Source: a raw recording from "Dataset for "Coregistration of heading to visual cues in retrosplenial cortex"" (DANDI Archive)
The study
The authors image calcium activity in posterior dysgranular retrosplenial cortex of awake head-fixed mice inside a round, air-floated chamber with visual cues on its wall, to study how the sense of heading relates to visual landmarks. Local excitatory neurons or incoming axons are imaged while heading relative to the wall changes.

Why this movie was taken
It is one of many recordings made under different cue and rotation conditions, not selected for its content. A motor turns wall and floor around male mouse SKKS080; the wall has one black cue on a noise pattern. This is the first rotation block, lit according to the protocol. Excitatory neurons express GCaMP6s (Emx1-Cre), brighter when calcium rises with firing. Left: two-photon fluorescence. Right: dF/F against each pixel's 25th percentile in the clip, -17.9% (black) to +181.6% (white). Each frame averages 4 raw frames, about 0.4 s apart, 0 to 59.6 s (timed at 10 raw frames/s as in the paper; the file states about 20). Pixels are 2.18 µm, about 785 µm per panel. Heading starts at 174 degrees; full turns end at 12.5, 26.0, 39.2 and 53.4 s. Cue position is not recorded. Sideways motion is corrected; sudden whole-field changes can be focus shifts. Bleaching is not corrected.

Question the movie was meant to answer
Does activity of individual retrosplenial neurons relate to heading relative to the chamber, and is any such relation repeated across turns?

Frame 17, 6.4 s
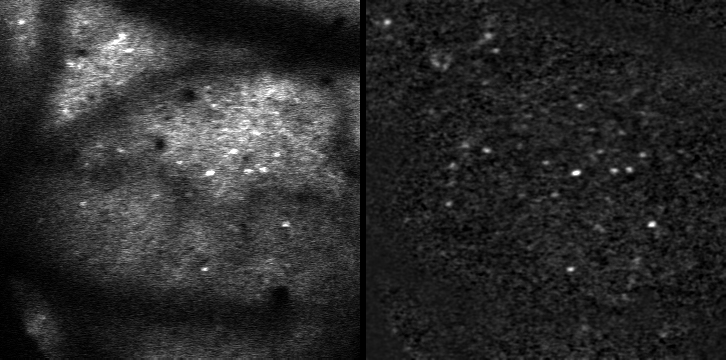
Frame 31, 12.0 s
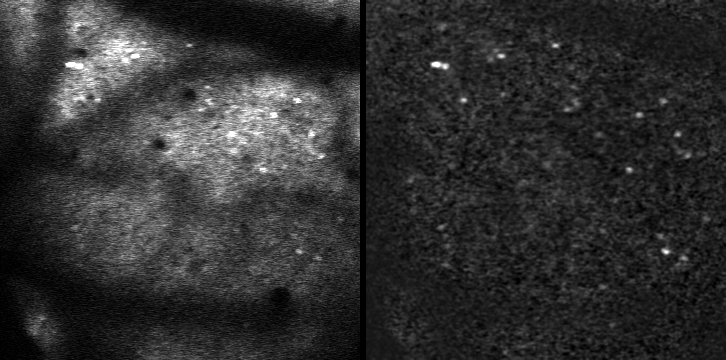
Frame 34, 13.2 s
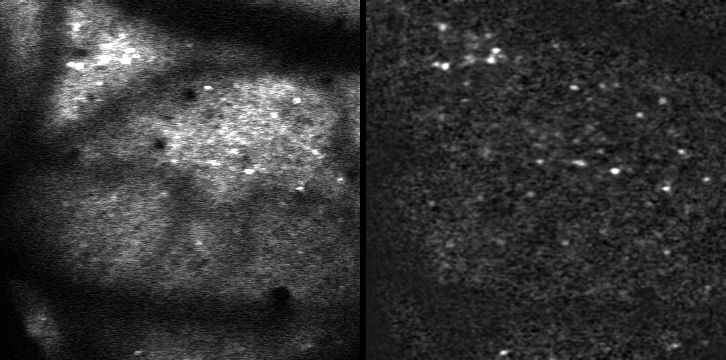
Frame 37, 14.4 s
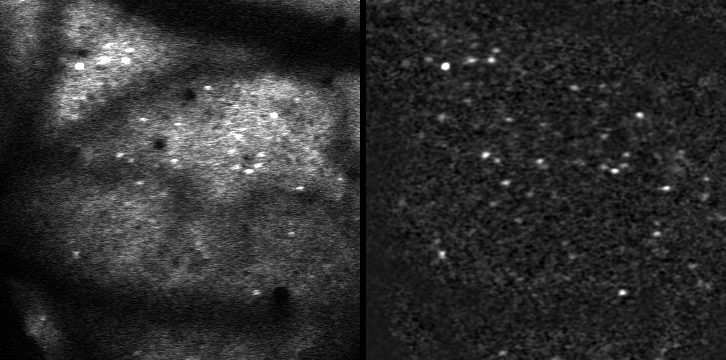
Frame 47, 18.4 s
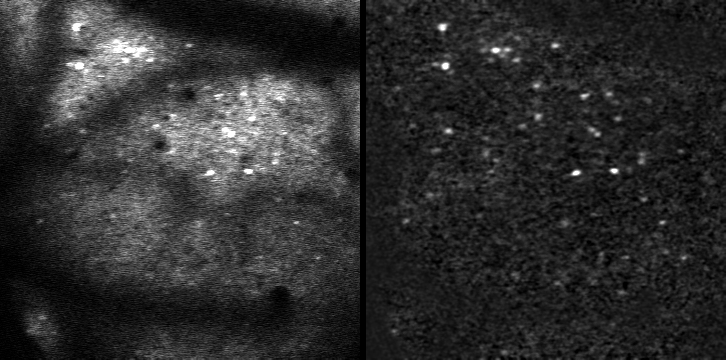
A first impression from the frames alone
Ensemble membership seems to change around turn three: some early cells are lost and new ones stay. Seen: the strong lower central neuron fires in turns one and two and gives no comparable burst later. An upper-window neuron at the outer edge is strong for seconds at 40.8-44.0 s and again at 54.4-58.0 s, but not visible in the displayed frames of turns one to three. A lower-field neuron is strong at 35.2-37.2 s and again at 47.6-49.2 s, with no matching burst in turns one or two. In turn three the lower-left neuron and the adjacent upper-window pair are silent. Inference: besides a heading-repeated core, the code may reorganise within a minute, with turn three as a transition. Alternatives are a change in arousal, adaptation to the rotation, or slow z-drift bringing a different layer of cells into focus. Retrosplenial drift is usually discussed over days, so a change over tens of seconds would deserve attention.

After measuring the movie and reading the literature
One odd turn, not a reorganised heading code
In one recording of a mouse whose surroundings were rotated, the set of active brain cells looked unusual during one of five turns, but the cells that seemed to drop out or join were no more numerous than chance gives and heading tuning was kept; the cause of the odd turn is untested.

The tests that would decide the cause come first: pupil, running, a focus reference and later rotation blocks were not available, so why the third turn differs is untested.

The reader saw that some retrosplenial neurons fire only in early turns and others only in late ones, and asked whether the heading code reorganises around turn three.

The examples are partly right. A lower-field neuron appears only from 35 s, and an upper-edge neuron is far stronger in turns 4 and 5, though already active in turns 2 and 3. The strong lower central neuron bursts again in turn 4; its neighbour at x=209 is the truly early one. The lower-left neuron and one of the upper pair are silent in turn 3 and then fire again.

Across 428 ROIs, two blocks are not established. At matched headings the block statistic is no larger than independently time-shifted cells give (p about 0.20). Early-only and late-only cells number 55, against 51.8 by chance. The heading-blind version is marginal (p=0.048), and planted controls show that the test would usually miss a block involving 20% of cells. A modest reorganisation is unproven rather than excluded. A short excerpt of sparse bursting can itself produce such cells.

What stands out is turn three. Its activity resembles the other turns less than chance predicts (0.024 vs 0.119, family-wise p=0.008), in upper and central windows but not the lower field. Heading tuning is as strong then as in other turns. I cannot claim that the silenced cells actively return: 22 of 44 do, just as chance predicts. Early and late turns also resemble each other only as chance predicts.

The odd third turn occurs in 1 of 6 movies. A second recording of the same field lacks it, though 31 of 34 'lost' and 14 of 21 'gained' cells are active there. Some other movies do change slowly: two exceed the null on the block statistic and four fall off with lag, and another has an odd first turn.

I infer a passing change of state over sparse, variable firing. Fewer active cells late in turn three and the slow axis recurring in the second recording (p=0.018) fit; the early-late axis does not recur (p=0.18). A small focal shift remains possible, because the structural measure showed no excursion but also failed to detect planted blur.

The source passages read do not report turn-by-turn membership. Arousal-linked firing changes over tens of seconds are already described in frontal cortex, so only an unreplicated retrosplenial example is left as new.

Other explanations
1. Lasting two-block reorganisation (the reader's inference), about 10%. For: heading-blind p=0.048; turns 4-5 most similar pair (0.28, itself within the null). A per-cell turn permutation gives p=0.001 but breaks temporal continuity. Against: matched-heading p about 0.20; no excess of lost or gained cells; early-late similarity at chance; several examples fire again.
2. Focus drift, about 15% as main contributor. For: a structural component creeps monotonically and turn 5 correlates least with the others. Against: with cell and edge pixels removed, turn 3 correlates 0.973-0.987 with other turns. An earlier outlier at 24-32 s vanished with that masking; a bright bottom-edge cell probably caused it. Planted in-plane blur was not detected (0.976 to 0.977-0.978), so this test is weak and small focal shifts are not excluded. A z-reference stack was not available.
3. Gradual drift or adaptation, about 10%. For: steeper lag slope in four other movies; activity declines after onset in rec_16005610 (0.254 to about 0.10-0.12). Against: main slope does not exceed null (p=0.21).
4. Processing. Bleaching is unlikely: brightness recovers. Checker noise is highest at 40-48 s, not in turn 3. Display clipping compresses peaks but cannot make cells silent. Four-frame averaging mixes only 0.4 s. The 60 s excerpt can produce early-only and late-only cells, since it holds few bursts per cell.

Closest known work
Nearest: PMC6458908 (opened, passages): mouse frontal cortex firing changes over tens of seconds to minutes, largely set by arousal, with some cells moving opposite to the population. Same: timescale. Differs: electrophysiology, frontal, arousal measured. Left as new: one unreplicated example in retrosplenial cortex under rotation, with heading tuning kept.
PMC9481246 (opened, passages): pupil and running changes lower representational similarity between blocks of repeated stimuli. Same logic as the state explanation; differs in stimulus, area and longer blocks.
PMC8397750 (opened, passages): V1 responses vary largely stochastically across trials within a session; a stable population code survives. Differs: V1 movies, main result over weeks.
PMC12685297 (opened, passages): repeated sounds activate differing sparse ensembles. Another area.
PMC11316801 (opened, passages): retrosplenial task variables differ in stability across days.
PMC5557927 and PMC13278330: seen in search only, not opened.

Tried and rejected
- First cell finder missed or misplaced several named cells; replaced by direct ROIs and a new finder.
- Per-cell turn permutation (block p=0.001) rejected as a null because it ignores burst continuity between neighbouring turns.
- A structural outlier at 24-32 s suggested a focus shift; it disappeared after masking borders and widening the margin around cells.
- Blur as a focus positive control was not detected, so the focus test is weak.
- 'Half the silenced cells come back' was my first evidence for a return; the null predicts the same, so it is withdrawn.
- Early-late axis is not a significant shared axis in rec_16005610 (p=0.18).
- Block test on strong, upper/central, lower and unthresholded cells: none significant (p 0.17-0.48).
- Regression on z-position, pupil or running, and later rotation blocks: not available.
- The null shifts cells independently, so a small p shows only that cells do not change independently, not why.

